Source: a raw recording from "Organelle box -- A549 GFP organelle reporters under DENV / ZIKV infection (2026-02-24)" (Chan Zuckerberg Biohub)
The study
Live A549 human lung adenocarcinoma cells, each well carrying one GFP-tagged organelle marker, were imaged in 3D every 6 h on a spinning-disk confocal in four conditions: two uninfected replicate wells, dengue virus and Zika virus. The collection lets organelles be compared with and without infection. Nobody chose this field for what it shows, and it may be uneventful.

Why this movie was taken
It is one field of an uninfected control well (A1), so no virus was added. Left panel: GFP-tagged MAP4, a marker for microtubules, as the archive's maximum projection, which may not span the cells' whole depth. Right panel: the same field in label-free phase, one plane, reconstructed from brightfield. Scale 0.352 µm per pixel. There are only 4 frames, at 0, 6, 12 and 18 h after the first frame; filming began a few hours after virus was added to the infected wells. Cells can move, divide or detach unseen between frames. Contrast is fixed, with gamma 0.7 on the fluorescence, and the brightest parts can saturate. Bleaching, drift and focus are not corrected. The predicted nucleus and membrane channels are not shown.

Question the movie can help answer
What do the MAP4 signal, cell shape and cell number do over 18 h without virus, as a baseline for the infected wells?

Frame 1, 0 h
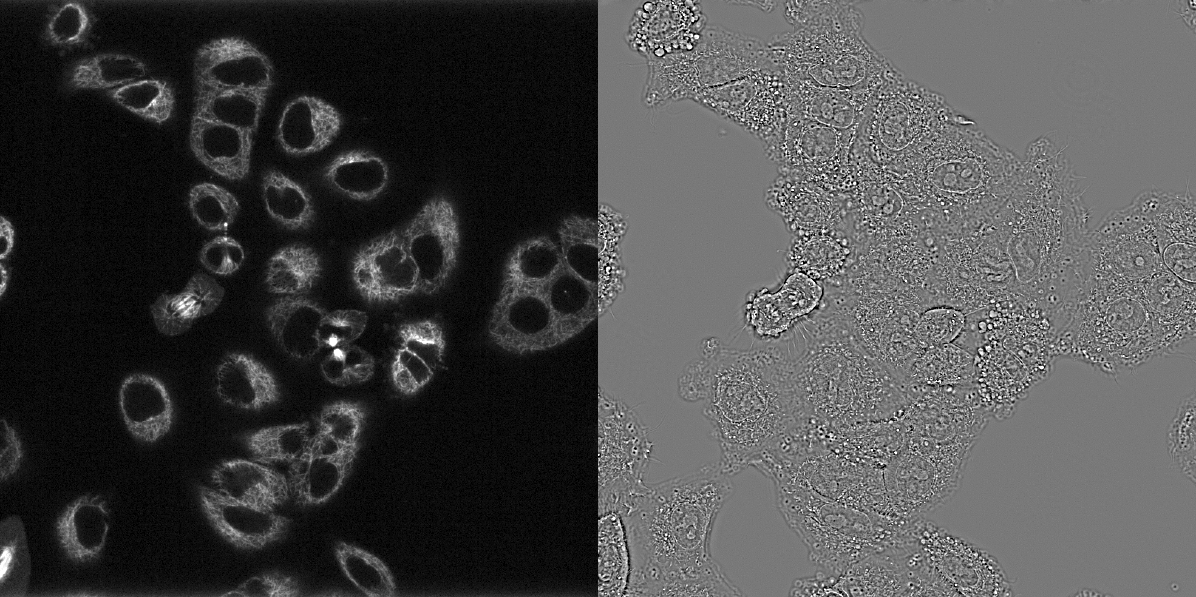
These are A549 lung adenocarcinoma cells growing as a cohesive epithelial island over about 60% of the field, with open substrate around it. MAP4 binds along microtubules and stabilises them, so its GFP tag reports the polymer that organises organelles, carries cargo and, in mitosis, is rebuilt into the spindle. Flaviviruses, including dengue and Zika, are known to rearrange the cytoskeleton as they build replication organelles [PMC10766649]; this uninfected well asks how much microtubules, cell shape and cell number change without virus.

The population is already proliferating. Most cells are in interphase, with a fine MAP4 meshwork caging a nucleus that excludes the marker. Phase shows the cells spreading well beyond this mesh, so the projection probably misses thin peripheral cytoplasm. At the island's left margin, a cell is in late anaphase: it has elongated and is starting to pinch at the waist, a dense MAP4 midzone fills its centre and a weaker aster lies at each pole. The dark gaps between midzone and asters are probably the separated chromosomes, which are not labelled. A cell cut by the lower-left edge of the field probably holds a spindle too. Near the island's centre, two daughters are finishing cytokinesis: dense bundles face each other across a narrow gap, as expected at a midbody, where packed proteins often exclude label. Another pair, just above the anaphase cell, is joined only by a thin, beaded bridge, probably later in abscission. A few cells have MAP4-lined clefts between nuclear compartments, suggesting lobed or multiple nuclei, so some nuclear irregularity exists without infection.

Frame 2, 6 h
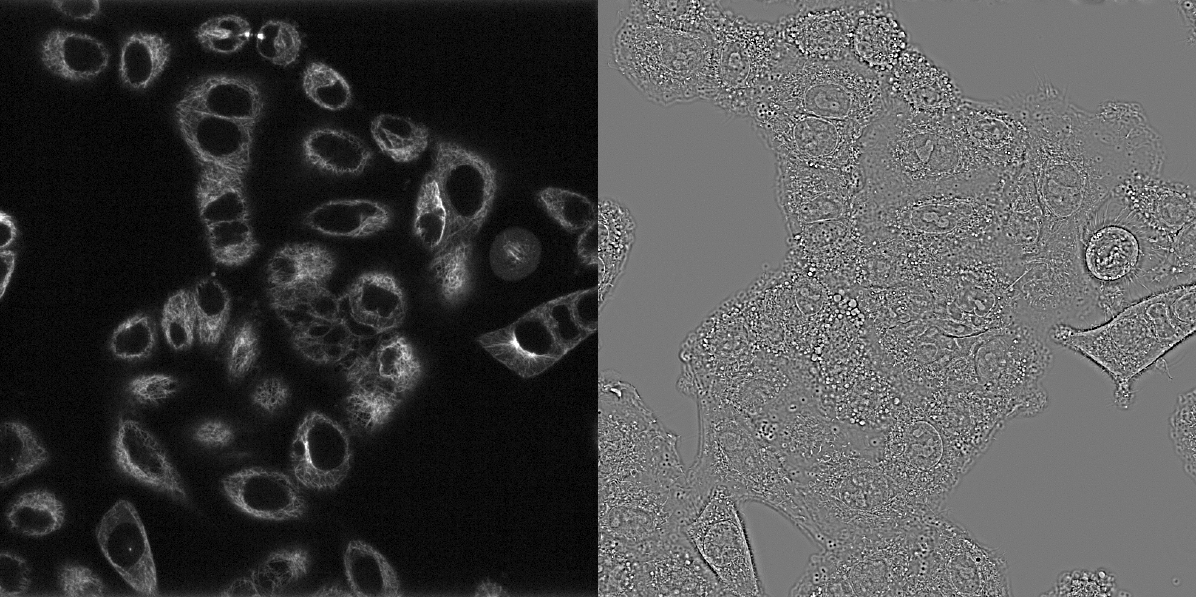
The island keeps proliferating, and its divisions appear to run to completion without virus; cells now cover about 70% of the field. The left-margin anaphase cell is gone and interphase cells occupy that area, so it has probably finished dividing, although the 6 h gap hides the event. The central midbody and the beaded bridge have also disappeared, consistent with abscission and rebuilding of interphase arrays. A new pair at the top is now in cytokinesis, with two dense MAP4 bundles flanking the midbody gap. At the right, a rounded cell holds a compact spindle amid diffuse MAP4; mitotic phosphorylation lowers MAP4's affinity for microtubules in other systems [PMC7479186].

In the centre, microtubules wrap several voids about 4–11 µm across. Phase outlines smooth compartments there, some with nucleolus-like spots, so these are probably small, lobed or multiple nuclei. The bright granules crowded beside this group are much smaller, at most about 2.5 µm, probably vesicles or lipid droplets. Neither feature alone can therefore mark infection. At the right, where flat cytoplasm with several nuclei lay before, a sharp-edged strip of cytoplasm now bows inward between tapering tails. It has probably retracted, and microtubules radiate from a bright juxtanuclear focus, probably a centrosome. Another sharp-edged cell at the lower left holds partly diffuse MAP4 around an intact nuclear void; it may be approaching mitosis or contracting. Several meshes lack a nuclear void and are probably glancing sections, making counts approximate.

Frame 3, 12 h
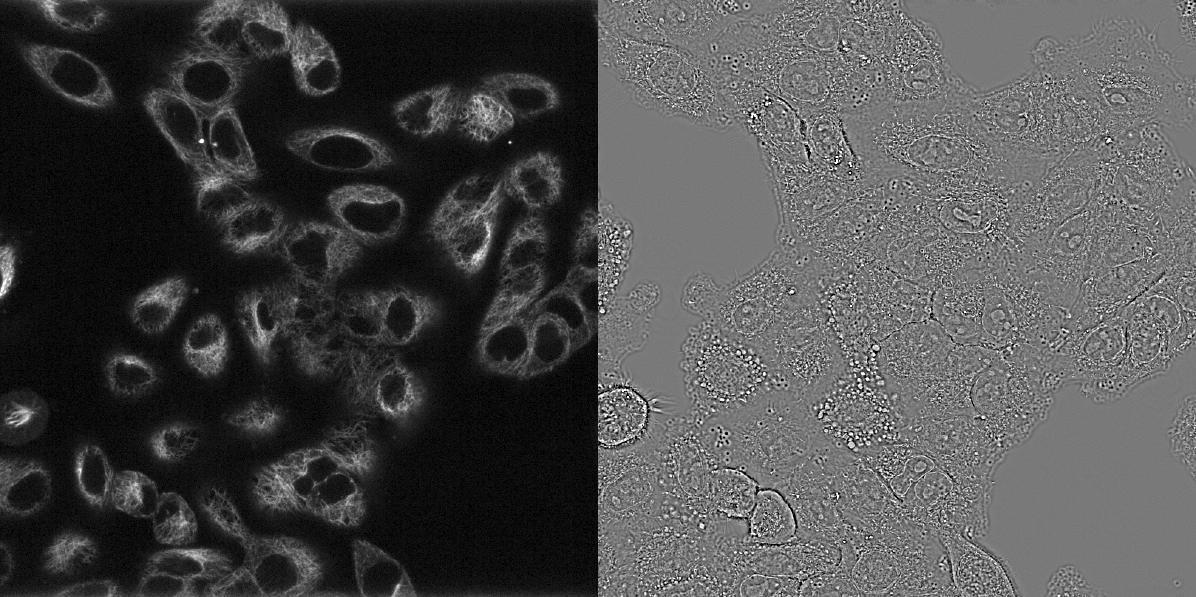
The uninfected island is still dividing, and it is now spreading over bare substrate: cells cover about 80% of the field, with the largest advance into the upper-right opening, while the gaps toward the lower left have largely closed. The rounded mitotic cell at the right is gone, with interphase meshworks nearby, so it probably divided and its daughters respread, unseen. The top cytokinetic pair has likewise lost its midbody bundles. A new rounded cell at the left margin holds a compact spindle amid diffuse MAP4, and fine fibres around it in phase are probably retraction fibres, which keep mitotic cells anchored [PMC9106588]. Toward the upper left, paired cells have small bright MAP4 spots between them, probably a late midbody bridge. Two compact, sharp-bordered neighbours in the lower-left part of the island may be recent daughters still flattening; they lie near where the sharp-edged cell with diffuse MAP4 stood, which could be their mother.

The sharp-edged strip at the right has respread. Several nuclei again sit in flat, filamentous cytoplasm with a rounded outer margin, without the intense juxtanuclear focus, so that retraction was reversible and local. A flat cell at the lower edge has now taken on a similar sharp-edged form, with weak, diffuse MAP4 and one bright bundle beside its nucleus. Reversible contraction, or preparation for mitosis, could produce this state, so it occurs without virus. The granule-filled cells persist, so heavy vesicle content is a lasting baseline feature.

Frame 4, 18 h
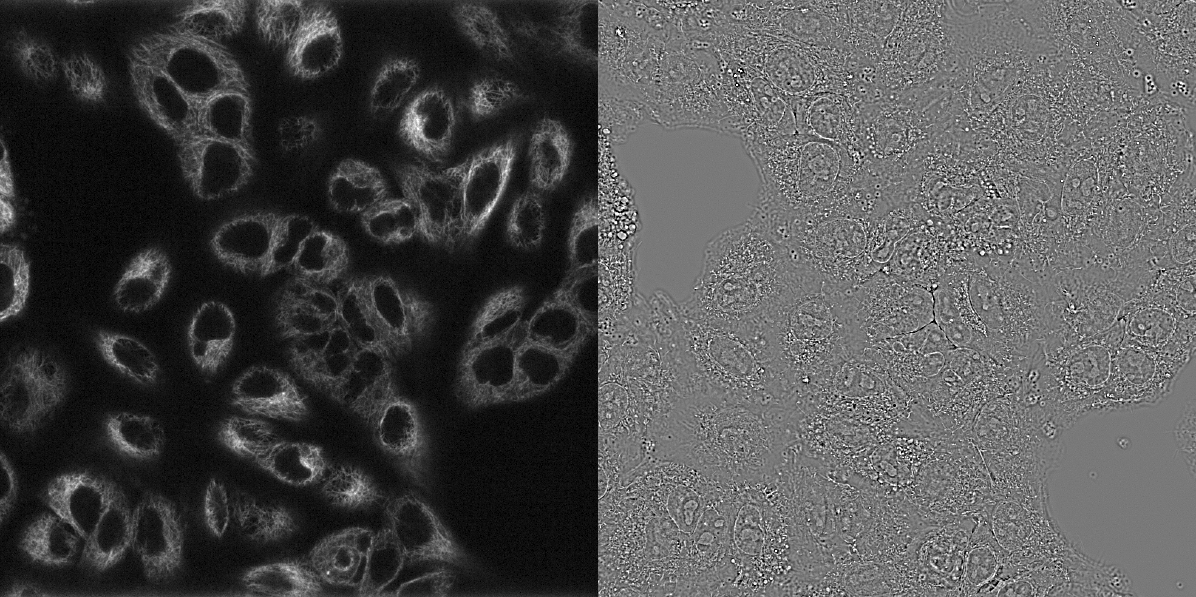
The uninfected island is closing into a near-continuous sheet: flattened cells have filled most of the upper-right gap and advanced into the left and lower-right openings. Growth and spreading probably both contribute. The left-margin spindle cell is gone, replaced by flat cells, one with a broad, weak MAP4 mesh; it probably divided unseen. The two compact neighbours have also disappeared among flat interphase cells, and the paired MAP4 spots at the upper left are lost, consistent with respreading and completed abscission.

No clear spindle is visible now, but one time point cannot show that crowding has slowed division. Interphase arrays remain filamentous, often densest on one side of the nucleus; one nucleus is indented around such a focus, probably where the centrosome sits. Granule-rich and multi-compartment cells persist, and near the lower edge MAP4 rings a small inclusion of unknown identity. The baseline is therefore continued spreading with dynamic, varied microtubule arrays, without widespread collapse or cell loss.

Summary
Uninfected A549 cells grow as a cohesive island, and MAP4 decorates the microtubules they remodel between interphase and division. At 0 h most cells hold a filamentous array around a MAP4-free nucleus, while one cell is in late anaphase, another at the field edge probably holds a spindle, and two pairs remain joined late in division. By 6 h the bridges are gone, consistent with completed abscission, and a new spindle cell and a new cytokinetic pair have appeared. At 12 h another rounded cell holds a spindle, a pair at the upper left probably shares a late midbody, and flattened cells cover former gaps. By 18 h no clear spindle remains, and the cells form a near-continuous sheet with openings at the left and lower right. Each mitotic figure is absent one frame later, so cells probably round, divide and respread within 6 h, but no division was followed throughout. Spreading, proliferation and perhaps entry from outside the field together closed the substrate.

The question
The movie answers partly. MAP4 stays filamentous in interphase at all four times, with varied density and orientation; mean brightness within the labelled arrays falls by only about 12%, which bleaching, flattening or focus could explain. Spindles at 0, 6 and 12 h and cytokinetic bundles at 0 and 6 h are normal cell-cycle states. Cell shape is mostly flat and spread, with transient rounding and, at the right, local retraction that reverses by 12 h. Covered area rises steadily, about 59, 69, 80 and 90% of the field. A rough count of enclosed nuclear voids also rises, 22, 28, 33 and 38, but glancing sections, multi-compartment cells and movement across the edges prevent a true cell count or doubling time. Three other uninfected fields likewise go from about 58–66% to 89–91% covered, and all still show dividing or late-dividing cells at 18 h, so the missing spindle here is no sign that growth stopped. There is no widespread rounding, detachment or array collapse, although isolated losses could be missed. These few fields, some sharing a well, give little idea of well-to-well variation and cannot show a viral effect.

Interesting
1. Granule-rich cells persist without virus; the bright granules near the centre at 6 h are up to about 2.5 µm across. They could be lipid droplets, lamellar bodies or swollen endolysosomes. Their presence is secure, their identity is not; BODIPY, LAMP1 and ABCA3 labelling would separate them. Dengue capsid protein accumulates on lipid droplets [PMC2760139], so a prior droplet load could matter.

2. MAP4-lined clefts divide nuclear voids at all four times. In the central group at 6 and 18 h the compartments are about 4–11 µm wide, and phase shows smooth outlines and nucleolus-like spots in several. They could mean lobed nuclei, failed cytokinesis or tightly apposed cells. I am fairly sure they are nuclear and unsure of their cause; nuclear and membrane labels with imaging every few minutes would distinguish these.

3. Flat cytoplasm turns sharp-edged, with a bright juxtanuclear MAP4 focus, at the right at 6 h and at the lower edge at 12 h; the first respreads within 6 h. This could be reversible contraction or preparation for mitosis. The change of shape is secure, the cause is not; faster imaging with a centrosome and a cell-cycle reporter would decide.

4. At 18 h MAP4 rings a small inclusion near the lower edge. It could be an engulfed cell, a vacuole or a folded nucleus. Confidence is low, since it appears in one frame; full z-stacks with membrane, DNA and LAMP1 labels would test for cell-in-cell uptake.

